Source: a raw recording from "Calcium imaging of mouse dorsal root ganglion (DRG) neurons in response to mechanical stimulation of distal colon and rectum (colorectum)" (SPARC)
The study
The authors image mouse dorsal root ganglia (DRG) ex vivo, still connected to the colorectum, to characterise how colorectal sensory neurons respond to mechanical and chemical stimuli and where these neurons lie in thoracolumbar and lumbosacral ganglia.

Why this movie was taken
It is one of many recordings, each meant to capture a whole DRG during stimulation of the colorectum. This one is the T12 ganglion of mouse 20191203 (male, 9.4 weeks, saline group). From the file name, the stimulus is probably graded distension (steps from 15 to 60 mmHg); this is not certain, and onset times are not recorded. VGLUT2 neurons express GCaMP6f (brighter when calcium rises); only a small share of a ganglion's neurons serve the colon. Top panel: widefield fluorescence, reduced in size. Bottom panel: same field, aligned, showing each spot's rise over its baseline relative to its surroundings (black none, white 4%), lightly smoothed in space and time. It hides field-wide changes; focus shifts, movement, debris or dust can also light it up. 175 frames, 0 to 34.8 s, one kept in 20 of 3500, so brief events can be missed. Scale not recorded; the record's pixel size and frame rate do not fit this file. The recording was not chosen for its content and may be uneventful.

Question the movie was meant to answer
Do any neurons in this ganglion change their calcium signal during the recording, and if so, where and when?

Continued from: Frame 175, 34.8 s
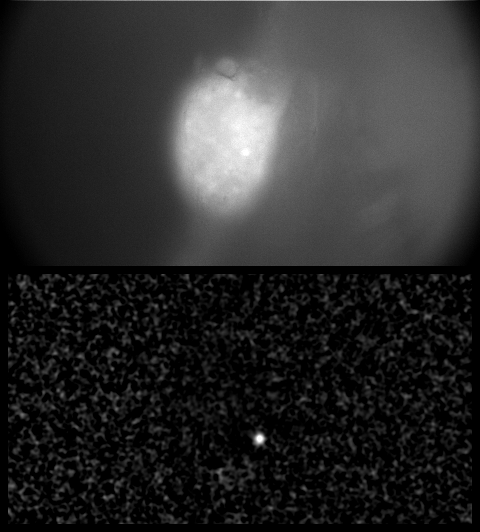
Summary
Stretch-sensitive endings in the gut wall send spikes along DRG axons. Spikes that invade the cell body open calcium channels, so GCaMP6f brightens, then dims as calcium is cleared. Most of this T12 ganglion's neurons stayed quiet, and none rose clearly in the first 10.6 s.

One neuron, touching but separate from a steadily bright soma, was active from about 11 to 13.5 s, rested for about 10.5 s, then fired again from about 24.4 to 29 s with peaks at 24.6, 25.6, 27.4 and 28.2 s. A dimmer neuron on the opposite flank rose from about 19.4 s, peaked near 20.8 s, stayed slightly raised with a small second peak at 26.4 s and returned to baseline by about 28 s. A third neuron, about three soma widths from the first, rose from 28.6 s, reached the top of the map's range by 29.2 s, dipped briefly near 34.0 s and was still high at 34.8 s. Spikes are inferred from calcium. The weak signals near the lower pole probably reflect position drift: tissue there slid steadily by a small fraction of a soma width while the rest of the ganglion stayed put.

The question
Yes. Two neurons near one flank change their calcium convincingly. The first is near noise at 10.6 s, clear at 11.0 to 13.2 s, almost gone by 14.2 s and strong again at 25.6, 27.4 and 28.2 s. The second is near noise at 28.4 s and strong from 29.2 to 34.8 s. The cell on the opposite flank is weaker but probably real, clearest at 20.0 to 22.2 s. All three positions also light up in another recording of the same ganglion, made during fluid flow along the gut lining, which supports three real, excitable somata.

The movie answers where and when for these cells, with timing coarse because 19 of every 20 frames were dropped. It cannot show whether the colorectum drove them, because stimulus times are missing. Weak, brief or ganglion-wide changes may also be hidden.

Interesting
First, the two strongest neurons have different patterns: one waxes and wanes over a second or so, while the other stays high for more than six seconds with a slow sag. The fluid-flow recording shows the same contrast, so the pattern seems to belong to the cell or its ending. GCaMP6f separates spikes up to about 4 Hz in such somata but not at 8 Hz [PMC6513768], so the first may fire slowly in groups and the other faster and more steadily, or they may clear calcium differently. Full-rate unclipped traces during timed stretch, with soma recordings, would test it.

Second, the third neuron rises as its neighbour winds down, between 28.4 and 29.2 s. This looks like a handover, but in the fluid-flow recording both are high together for about four seconds. One cell therefore does not necessarily silence the other, and coincidence or different thresholds is likelier than coupling. Repeated trials with stimulus markers would show whether the order recurs.

Third, the same three neurons are active under both labels, distension and fluid flow. They could be muscular-mucosal afferents, a class described in lumbosacral ganglia that responds to both stimuli [PMC6513768], or spontaneously active cells that fire in any recording. I cannot choose between these. A recording without stimulation, and one after cutting the nerve between gut and ganglion, would separate them.

